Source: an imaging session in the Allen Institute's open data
# A resting visual cortex answers gratings in pulses, four times a second

A moving pattern is expected to make the visual cortex more active. In this mouse it did so during running. When the mouse sat still, which was most of the time, a grating lowered the average activity of nearly 4,000 neurons and set them pulsing together a little over four times a second. A faint grating did this as well as a strong one. The cortex lost little of its message in the process: tuned cells pulsed far more strongly for the grating they preferred, and fifty randomly chosen neurons were enough to tell which way a strong grating moved. About a second before the mouse stirred, the pulsing faded and the sparse cells of layer 1 tended to become more active.

## The circuit and the experiment

Primary visual cortex receives signals from the eye through the thalamus. Its layers 2 and 3 are packed with excitatory cells, many selective for the orientation and direction of moving edges, mixed with a minority of inhibitory cells. Above them lies layer 1, whose few neurons are inhibitory and sit among inputs from distant parts of the brain.

The mouse, a six-month-old male, made the fast calcium indicator jGCaMP8s in both excitatory and inhibitory neurons, concentrated in their cell bodies. A two-photon microscope followed 3,933 cells for 18 minutes in eight planes, 37 to 314 µm deep and 400 µm wide. Each plane was seen 9.5 times a second. Because the planes were visited in turn, two at a time, the population as a whole was sampled 38 times a second, fast enough to resolve the rhythm. Activity is given as ΔF/F, the percentage rise of a cell's fluorescence over its baseline. Brief flashes of background signal touched about 1% of the images, but neither the rhythm nor the fall in activity depended on those trials.

The mouse had no task and was free to run on a disc. It saw 240 gratings drifting at one cycle per second, in eight directions, at 10% or 80% contrast, mixed with 15 blank trials. Each lasted two seconds, with one second of grey between. Five minutes without gratings followed. The mouse was still on 203 trials and ran on 39, at a typical 22 cm/s. All measurements below come from this one session.

## Gratings set nearly the whole population pulsing

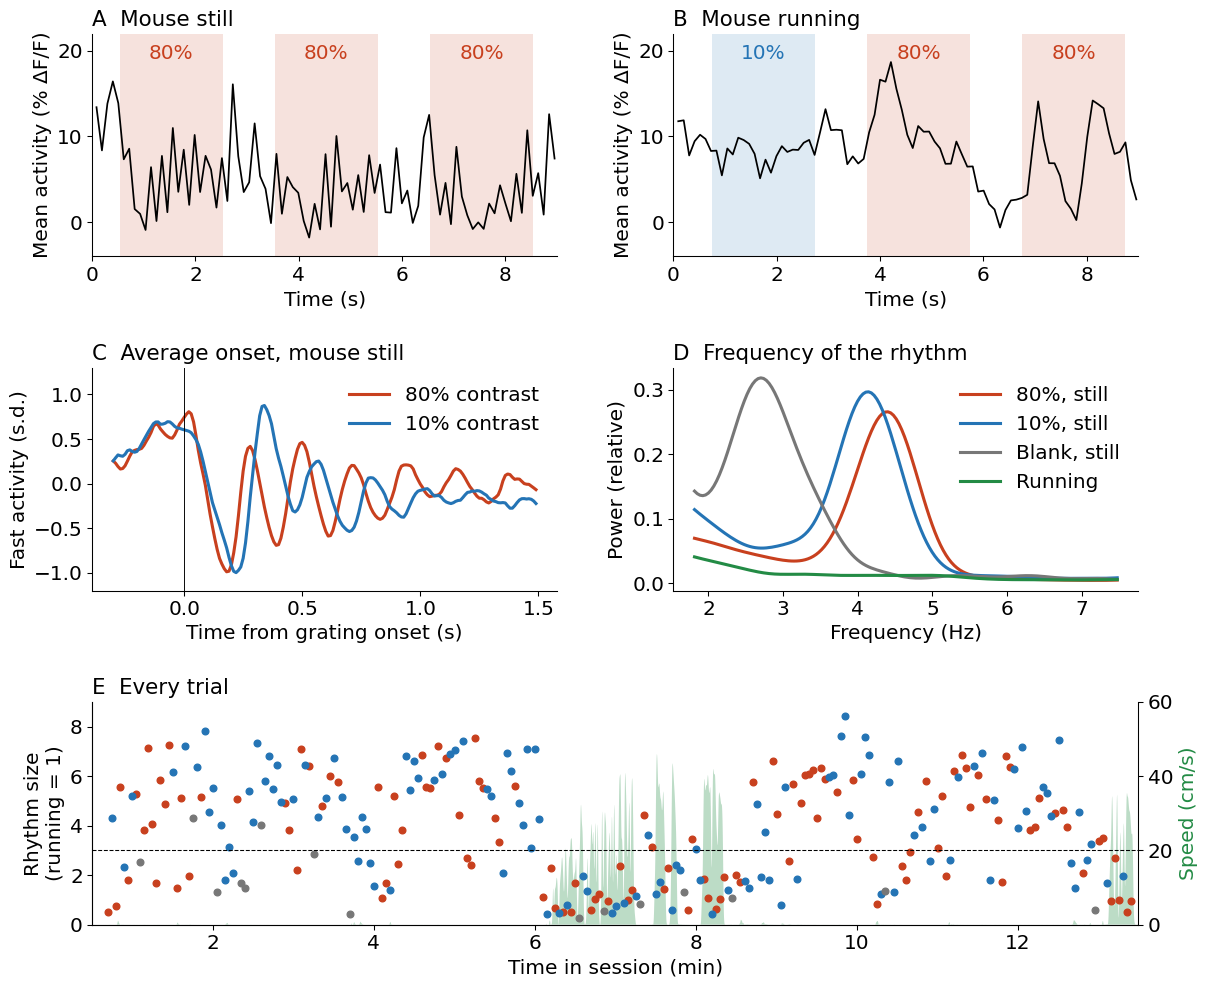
In the still mouse, a grating's first large effect was a dip in activity, deepest about 0.2 s after onset. At 80% contrast the population then rebounded at 0.28, 0.50, 0.71 and 0.94 s. At 10% the first rebound came about 60 ms later. The pulses often lasted through the grating, although after a second their timing had drifted too much from trial to trial to survive averaging.

The rhythm appeared on 148 of the 190 gratings seen at rest (78%), counting trials where its size was more than three times that typical of running. An eightfold change in contrast made no detectable difference to its size and only nudged its frequency, from 4.1 Hz at low contrast to 4.4 Hz at high. It was therefore the circuit's own tempo, since the grating itself cycled at 1 Hz. The resting cortex was not smooth beforehand. On blank trials, and before the first grating, it fluctuated at around 3 Hz. A grating seems to reset and speed up an oscillation to which the circuit is already prone.

Of all cells, 89% followed the beat more closely than they followed the beat of other trials, and none of these peaked in the opposite half of the cycle. Glow from the surrounding tissue cannot explain most of this, because 67% of cells still followed the beat when that glow was subtracted in full. The typical swing was 2.6% ΔF/F in the top two planes and 7.7% in the deepest, but much of that gap comes from the way background is removed at different depths. Relative to each cell's own brightness, the deepest cells swung only about one and a half times as much. Deeper cells also peaked earlier: those at 233 and 275 µm led those at 117 and 76 µm by about 15 ms.

Similar rhythms are known from electrical recordings. Visual stimuli evoke 3–5 Hz swings of membrane potential that reduce the responses of mouse visual cortex (Einstein and colleagues, 2017), and such alpha-like activity has been tied to the loop between thalamus and cortex (Nestvogel and McCormick, 2022). The likely mechanism here is a cycle of inhibition and rebound in that loop, which a weak stimulus is enough to trigger. The lead of the deeper cells fits a drive arriving from below, but the thalamus was not recorded.

## The rhythm is commonest in deep stillness

None of the 39 running trials had the rhythm, and stillness alone did not guarantee it. It appeared on 88% of still grating trials that lay more than ten seconds from any movement of the wheel, on 69% of those three to ten seconds away, and on 54% of those closer. Its size showed no steady trend over the session, and it returned in full after two minutes of intermittent running. In the last five minutes, when the gratings had ended and the mouse ran often, even the slower 3 Hz fluctuation was missing from the still periods.

This graded dependence suggests that arousal decides whether the loop can oscillate. Pupil size was not available to confirm that. Published work is also less absolute than this mouse. Gao and colleagues (2021) found that familiar stimuli evoke a 5 Hz rhythm, and they cite reports of it persisting during movement and high arousal. Whether familiarity mattered here is unknown. The rhythm was already present on the second grating of the day.

## The same grating lowers activity at rest and raises it during running

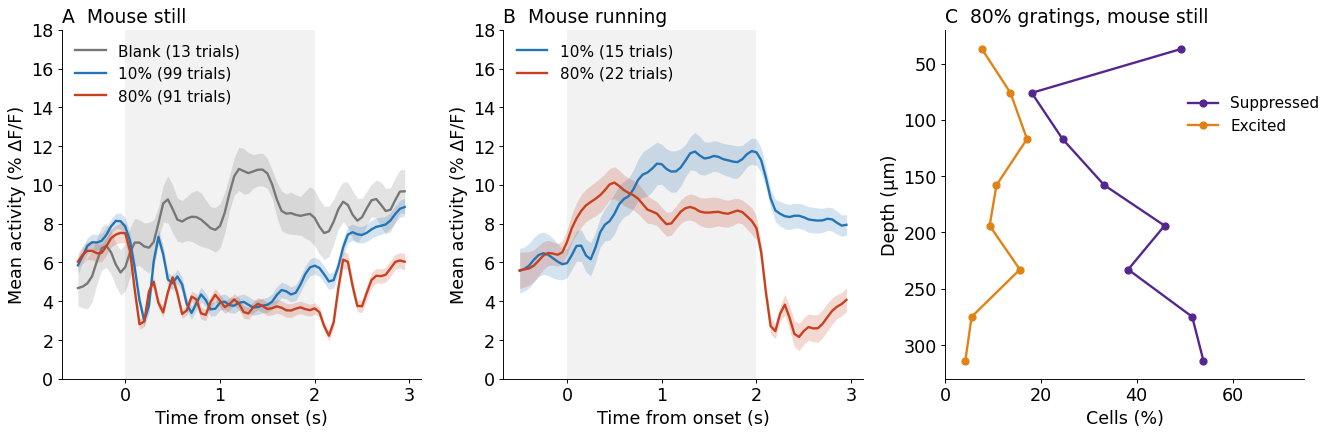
At rest, gratings of either contrast took mean activity from about 7% ΔF/F down to about 4%, while on blank trials it climbed to 9%. During running, activity started near 6% and rose to 9% for strong gratings and 10% for faint ones. The rise appeared in all three stretches of running, and the fall in the long rests on either side of the first two, so slow drift cannot account for the reversal.

Averaged over directions, strong gratings at rest suppressed 40% of cells and excited about 10%. Faint gratings suppressed a third and excited 7%. The suppression was repeatable: 99% of cells identified as suppressed on half of the trials also fell on the other half. It affected half of the cells in layer 1, and below that it became more common with depth, from 18% of cells at 76 µm to 54% at 314 µm. Most suppressed cells were not indifferent to the stimulus. Two thirds were tuned for direction, and only about one cell in six in the whole population fell below baseline for all eight directions.

Suppression went with the rhythm. Mean activity fell by 3.4 percentage points on rhythmic trials and by 1.4 on still trials without a clear rhythm. Strong gratings also left an after-effect in both states. Late in the following grey second, activity was 5.5% at rest and 3.2% during running, against 8.1% after faint gratings in either state.

Two observations temper the size of the suppression. When brief firing events were estimated from the fluorescence, the suppressed share was 20% and the excited share 13%. And the fall grew from 1.7 points in the first long rest to 4.5 in the second, mostly because activity between gratings had risen. Part of it may therefore be the interruption of a rebound that builds up between stimuli. Even so, gratings held the cortex below its undisturbed resting level, which had climbed to 6.0% in the ten seconds before the first grating and was 6.6% in the still periods after the last. A plausible account is that the silent part of each cycle removes background firing from most cells, and that this loss outweighs the firing of the few cells that prefer the grating.

## Each pulse is a burst of tuned activity

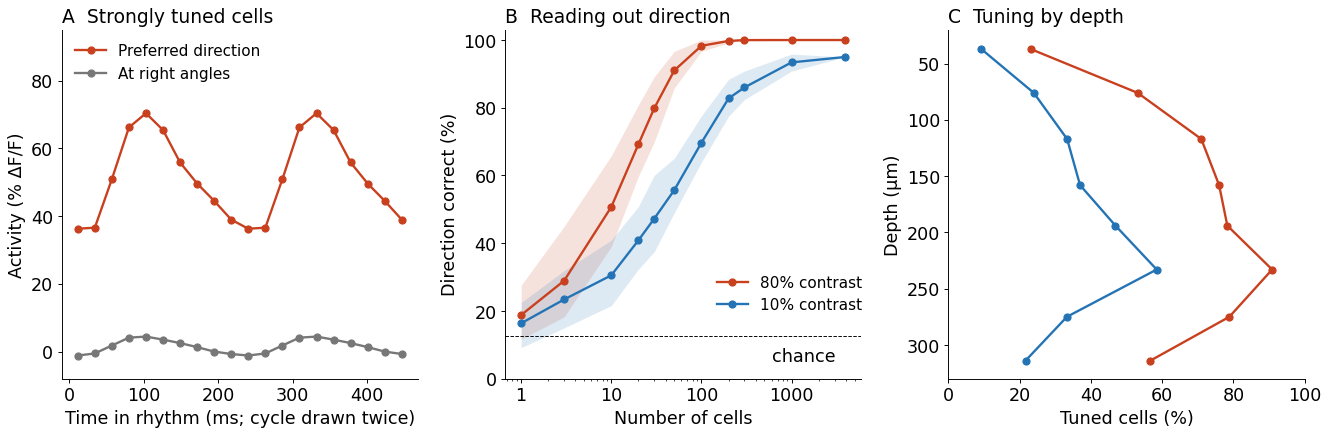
The rhythm could have been a uniform signal added to every cell. Instead its size in a cell depended on what the cell was seeing. About 340 strongly tuned cells, chosen on separate trials, swung between 36% and 70% ΔF/F in each cycle when shown their preferred direction. With a grating at right angles they swung only between −1% and 4%. The swing was thus about six times larger for the preferred stimulus, while the swing in the surrounding tissue changed by little more than a tenth. Stray light would not respect each cell's preferred direction, and brain movement would scale only with a cell's brightness, which differed far less than sixfold.

The rhythm behaves like a gate that opens and closes on a tuned input. Calcium signals outlast spikes, so the true interruptions in firing are probably deeper than they appear. Yet the gate cost the responding cells little. Across a broader set of tuned cells, activity for the preferred strong grating averaged 22% on rhythmic trials and 24% on still trials without a clear rhythm. For faint gratings it was 21% on both. The large difference came with running, which raised these responses to 38% and 26%. A single glimpse of one plane of about 600 cells identified the direction of a strong grating 98% of the time at the crest of a pulse and 91% in the trough. For faint gratings the figures were 79% and 67%.

## Fifty cells give the direction, and the best lie near 230 µm

At high contrast 73% of cells distinguished among the eight directions, and at low contrast 37%. On held-out trials, where guessing gives 12.5%, ten random cells identified a strong grating's direction 51% of the time, fifty cells 91% and a hundred cells 98%. Faint gratings needed roughly ten times as many cells for similar accuracy: a hundred gave 70%, three hundred 86% and a thousand 93%.

Pulsing did not spoil this code. A hundred cells were right on 99% of rhythmic high-contrast trials and 96% of running trials. At low contrast they scored 76% and 53%. The readout learned mostly from resting trials, so this does not show that rest is the better state, only that it is an informative one.

Depth mattered a great deal. The share of cells tuned to strong gratings rose from 53% at 76 µm to 91% at 233 µm, then fell to 57% at 314 µm. Fifty cells from 233 µm read a faint grating correctly 78% of the time, against about 40% for fifty from either 76 or 314 µm. The peak remained among cells of similar brightness or similar noise. Lower layer 2/3 may be best placed to combine and sharpen input from layer 4. That is a guess, and blurrier imaging could contribute to the decline in the deepest planes.

## One strong responder in eight prefers the faint grating

The response to a faint grating was not simply a smaller copy of the response to a strong one. Among the 500 or so cells that rose furthest above their blank-trial activity at rest, 13% preferred the faint grating in both of two independent halves of the trials, and 80% consistently preferred the strong one. Cells picked as favouring low contrast reached 33% ΔF/F for their best faint grating on fresh trials, and only 21% when that grating was eight times stronger, against 12% on blank trials. Contrast changed which cells led, but it largely preserved their meaning. Of cells tuned at both contrasts, 73% kept the same preferred axis, and the population patterns for strong gratings identified the direction of faint ones 97% of the time.

Millman and colleagues (2020) found many such low-contrast cells in layer 2/3. They proposed that VIP interneurons release the circuit from inhibition at low contrast, and that somatostatin interneurons restore it at high contrast. That could explain these cells. The same study reported a slight bias towards front-to-back motion at low contrast, which was not robust here. A quarter of the cells tuned at low contrast preferred that direction, twice the even share. The figure fell to 16% on still trials, no more than at high contrast. On still trials free of background flashes it was 9%, although a neighbouring direction then drew 23%.

## Layer 1 follows movement and is turned down by contrast

The 65 cells at 37 µm, presumably inhibitory given their position, behaved differently from those below. Only 23% were tuned to the direction of strong gratings. At rest their activity fell in steps with contrast, from 8.0% ΔF/F on blank trials to 3.5% for faint gratings and 0.8% for strong ones. The population as a whole barely distinguished the two contrasts in its mean level. Running lifted layer 1 to 14% for faint gratings and 8% for strong ones.

During the gratings, 48% of layer 1 cells clearly tracked running, compared with 6–10% in the next three planes and 27% in the deepest, whose mean activity rose at least as much. Layer 1 stood apart once the gratings had ended. Running then lifted it from 3.1% to 7.6%, while no other plane gained as much as one point. On grating trials, ten layer 1 cells told running from rest with 80% accuracy, where chance is 50%. Ten cells drawn from any depth reached 74%, and thirty reached 82%.

Excitation by running and suppression by contrast are known traits of VIP interneurons. Other layer 1 cells supply prolonged inhibition to the upper dendrites of excitatory neurons (Abs and colleagues, 2018). The cells here were not identified by type. A reasonable guess is that they weigh arousal signals against local inhibition recruited by contrast, making them most influential when the animal is active and the image is weak.

## The cortex changes state about a second before the wheel moves

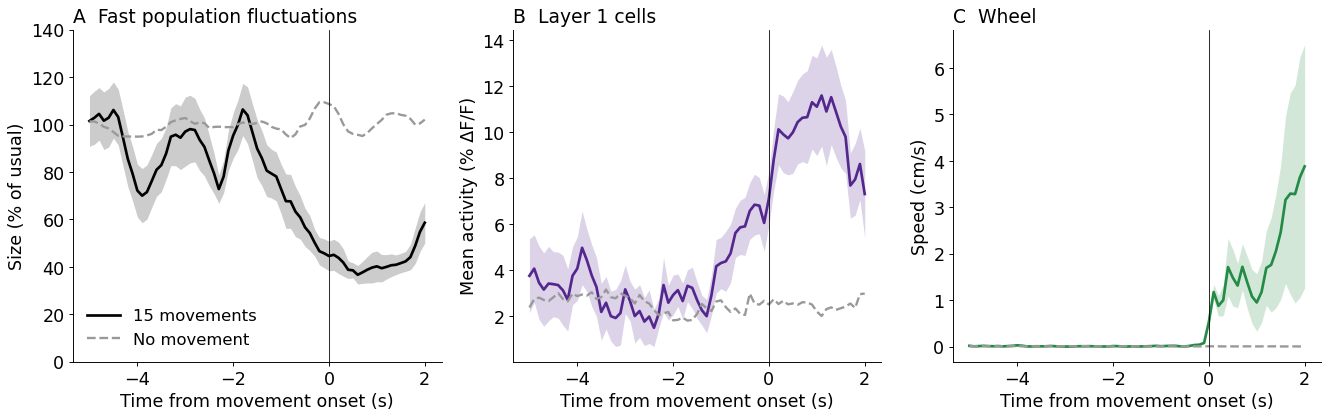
During the gratings the mouse began to move 15 times after at least five seconds of stillness. Most of these movements were small fidgets. Between 1.2 and 0.2 s before the wheel turned, the fast fluctuations of the population had already shrunk to half their size at matching moments of trials without movement. They were smaller before all 15 movements. Two to three seconds ahead, there was little difference.

Layer 1 gave a weaker sign, at the edge of what so few movements can establish. In the same final second its activity was 5.4% ΔF/F against 2.3% in the matched trials, and it was higher before 11 of the 15 movements. The tissue around these cells did not brighten, so the rise was their own. Mean activity from 76 to 233 µm hardly changed. The deepest plane rose about as much as layer 1, though there the surrounding tissue rose too.

This is better read as waking up than as a command to move. Only 11% of the calmest moments were followed by movement within two seconds, compared with 4% of other moments. Before seven further movements in the last five minutes, when the rhythm was already absent, the early rise in layer 1 was not reliable. The mouse may also have whisked or shifted its posture before the wheel registered anything. The simplest guess is that one arousal signal, perhaps acetylcholine or noradrenaline, both excites layer 1 and takes the thalamus out of its rhythmic mode. The next grating would then meet a cortex that responds with a sustained rise in place of pulses.

